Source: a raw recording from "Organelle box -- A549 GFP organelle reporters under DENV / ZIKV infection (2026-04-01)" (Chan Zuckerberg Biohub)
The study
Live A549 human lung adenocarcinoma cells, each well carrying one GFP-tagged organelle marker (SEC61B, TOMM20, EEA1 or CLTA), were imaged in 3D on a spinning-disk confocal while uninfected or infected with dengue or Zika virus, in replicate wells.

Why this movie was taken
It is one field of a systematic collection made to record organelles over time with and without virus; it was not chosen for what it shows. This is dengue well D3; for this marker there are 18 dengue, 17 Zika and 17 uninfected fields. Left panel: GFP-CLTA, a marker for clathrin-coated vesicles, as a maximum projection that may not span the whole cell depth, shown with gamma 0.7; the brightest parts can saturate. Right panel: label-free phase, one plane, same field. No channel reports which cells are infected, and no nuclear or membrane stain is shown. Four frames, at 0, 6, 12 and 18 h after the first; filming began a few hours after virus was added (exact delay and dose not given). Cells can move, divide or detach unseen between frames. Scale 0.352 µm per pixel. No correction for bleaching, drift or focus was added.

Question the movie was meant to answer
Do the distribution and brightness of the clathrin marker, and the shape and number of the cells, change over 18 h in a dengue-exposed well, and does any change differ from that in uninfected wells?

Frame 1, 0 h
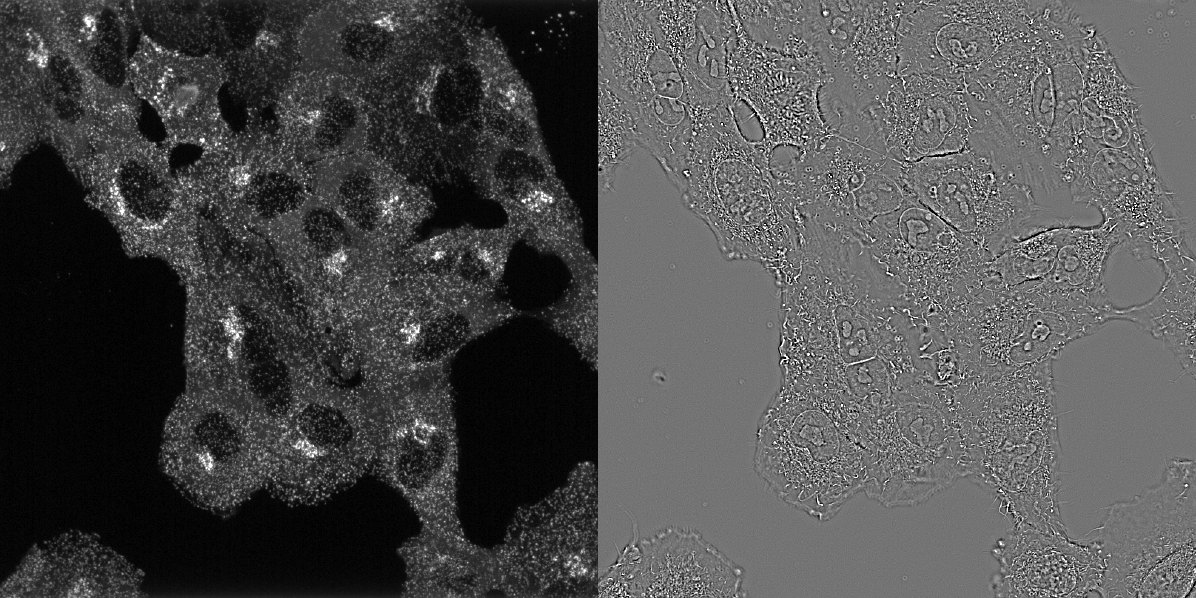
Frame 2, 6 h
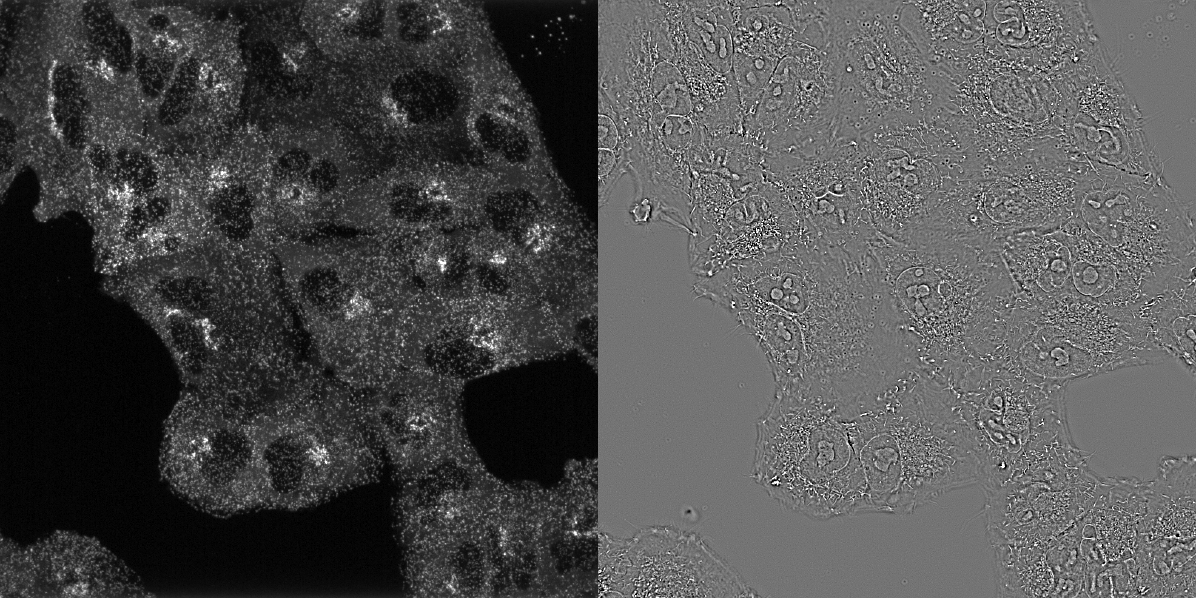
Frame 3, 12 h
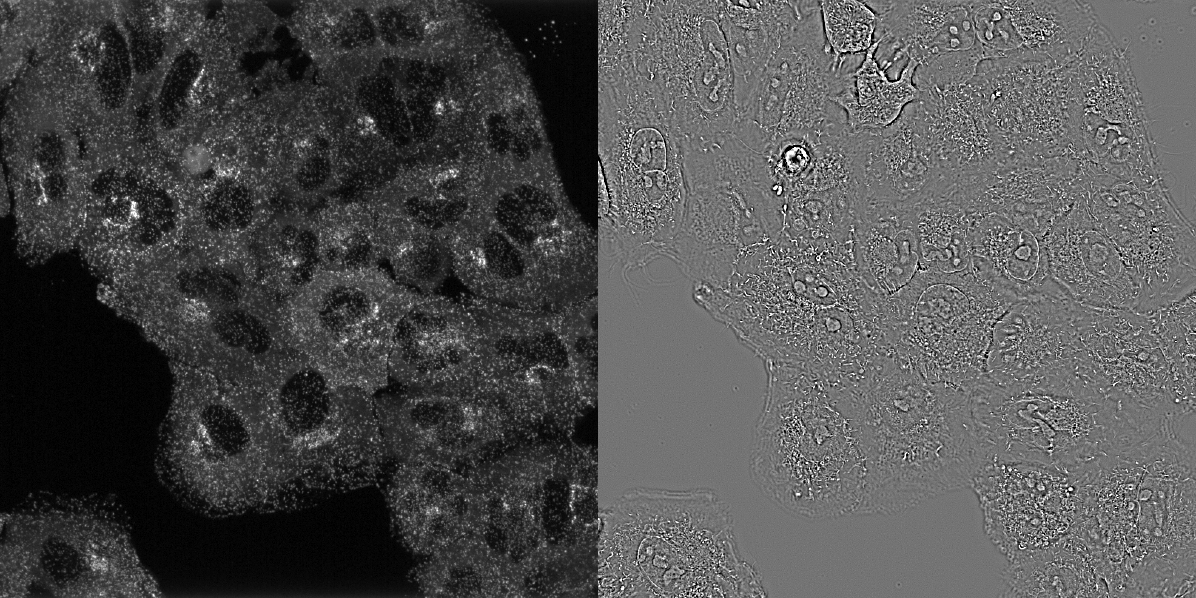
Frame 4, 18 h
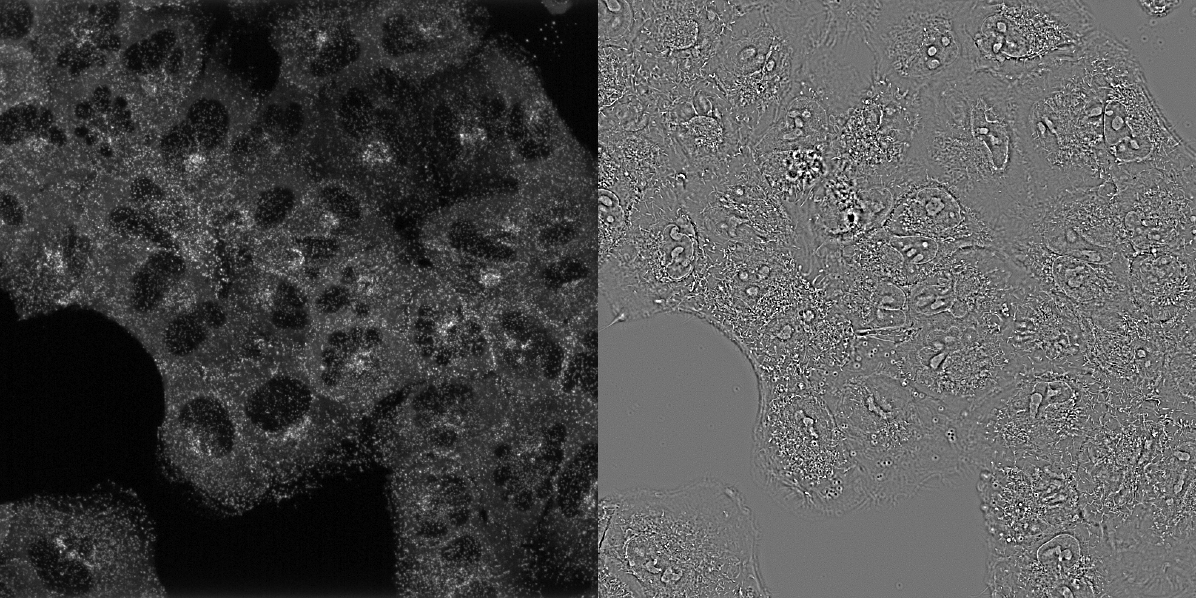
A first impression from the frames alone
Nuclei may go from horseshoe to rosette within 6 h, without an obvious division. At 12 h one cell has a horseshoe-shaped CLTA-free area around its CLTA cluster, and the neighbour with brighter haze has one nearly round nucleus. At 18 h two cells at nearly the same sites and in the same arrangement have rings or arcs of many small round CLTA-free lobes around central puncta. If these are the same cells, the nuclei were reshaped in interphase, perhaps by microtubule or dynein pulling around the centrosome, loss of lamin support, or Golgi and centrosome indenting the nucleus. The earlier notes favoured faulty mitosis. Identity across the gap is inferred from position, and a failed mitosis fits within 6 h. Notes report similar nuclei in uninfected fields, so dengue need not be the cause.

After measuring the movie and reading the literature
Lobed nuclei: reshaping without division not shown
Two neighbouring cells in a dengue-exposed well have many-lobed nuclei at 18 h, but one was already lobed at 12 h and the other may be a daughter of a round-nucleus cell that divided unseen, so reshaping without division is shown in neither.

The deciding tests, a DNA label and frames minutes apart, do not exist here. What can be asked is whether the frames show two nuclei becoming rosettes without division. They show it in 0 of 2 cells.

The end state is real. At 18 h two neighbours have several round CLTA-poor lobes around a clathrin cluster, with outlines and nucleolus-like bodies in phase for some lobes. Sharpness is steady and two control nuclei remain single at 18 h at all 12 segmentation settings. The maximum projection can lay puncta over a nucleus and exaggerate lobe number; it hides part of the left nucleus at 12 h.

The right cell was already beaded at 12 h: 7-8 bodies then, 6-7 at 18 h, total area within 4%. Its arc became a ring. That is at most rearrangement of existing lobes. Two haze patches brightened while the annulus did not, so its identity rests on position.

The left cell at 12 h has one round phase outline about 17 µm wide and the brightest cytoplasm of nine. At 18 h that area holds two nuclear groups: the lower rosette, and an upper nucleus with satellite bodies that the first reader did not mention. Their territories are the two brightest of 13 and the closest match of nine adjacent pairs; but 14 of 78 pairs over all cells match as well, so this is weak evidence. I infer that the cell divided and both daughters rebuilt their nuclei badly, at about 55% for a mitotic-exit origin overall. A bright neighbour may instead have moved in, or one cell may have failed to separate, since no border is visible.

Clear multi-part nuclei appear in 2 of 5 other movies, one of them uninfected (D2), so virus is not required for such nuclei. No ring as full as the right cell's was found in nine crops chosen by eye. Frequency was not scored; whether dengue changes it is untested.

Lobing after mitosis is established elsewhere. The nearest opened paper shows lobulation after division in progerin-expressing cells; slippage and YB-1 loss give related results. Zika viroplasms lie beside bean-shaped nuclei, not rosettes. The record has no paper and is silent on nuclear shape.

I keep the observation of lobed nuclei, correct the claimed sequence, and do not support division-free remodelling. The cause remains untested.

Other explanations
1. Interphase reshaping by microtubules/dynein, weak lamina or centrosome/Golgi indentation, about 15%. For: CLTA clusters lie in the concavities; in GFP L already looks indented at 12 h; R's arc became a ring at constant area, so modest interphase rearrangement of an already lobed nucleus fits. Against: R was lobed beforehand; L's area gained a nuclear group.
2. Mitotic slippage or failed cytokinesis in L, about 12%. For: no visible border between upper and lower; slippage gives deformed nuclei with microtubules in the invaginations (PMC13672370, opened). Against: upper and lower each have a CLTA cluster.
3. Different cells moved in, about 15%. For: the sheet moves; (358,250) is a possible 'upper'; haze is not specific. Against: arrangement and brightness rank persist.
4. Viral compartment indenting the nucleus, below 5% as a needed cause. For: Zika viroplasms lie beside bean-shaped nuclei and dengue makes similar viroplasms (PMC8699624, opened). Against: multi-part nuclei in uninfected D2; bean is not rosette. Infection of these cells is unknown. A dengue effect on frequency or degree is untested: the fullest ring was found only in this dengue field.
5. Projection, segmentation or focus artefact, below 5% for the lobes themselves. The maximum projection can lay CLTA puncta from above or below over a nucleus, and so cut a whole nucleus into apparent lobes; it does so in L at 12 h, and may exaggerate lobe number at 18 h. Single-plane phase outlines show some lobes are real.

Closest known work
Nearest: PMC13327547 (opened). Live and fixed imaging of progerin-expressing cells shows pronounced lobulation after division and envelope reassembly; HU-arrested cells show only a modest increase in misshapen nuclei. Same: lobing tied to mitosis. Differs: progerin, U2OS/HeLa/RPE-1, DNA label, frames every 30 min.
PMC13672370 (opened): slippage gives soft nuclei deformed by microtubules in G1; RPE-1 and megakaryocytes.
PMC4350100 (opened): YB-1 knockdown gives lobulated HeLa nuclei from faulty telophase, reduced by low nocodazole or thymidine.
PMC8699624 (opened): bean-shaped nuclei beside Zika viroplasm in SNB19 cells; no rosettes.
PMC10620154 (opened): light delays mitosis and alignment; a possible contributor only.
PMC8019731 (abstract only): microtubules and dynein drive neutrophil hypersegmentation in H. pylori infection; nearest to the first reader's mechanism, different cell type.
PMC2994903, PMC3702553 (abstracts only): CLTA and clathrin heavy chain act at the spindle.
Left as new: nothing demonstrated; only unexplained lobed nuclei in untreated-by-drug A549 CLTA-GFP cells.

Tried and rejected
A first segmentation script returned nothing; a lighter one replaced it. Whole-field counts of dark bodies were rejected: outlines include sheet edges and gaps, and counts rise in infected and uninfected fields alike. The equal 151.7 µm² for R at both times is chance and is replaced by the range over 12 settings. Small haze points and two patches showed R brighter at 18 h, against the annulus result; haze is therefore not used to prove R's identity. Overlapping annuli for upper and lower were replaced by non-overlapping territories. My earlier count of 5 of 5 movies with lobed nuclei was too generous and is narrowed to 2 of 5 after checking phase.

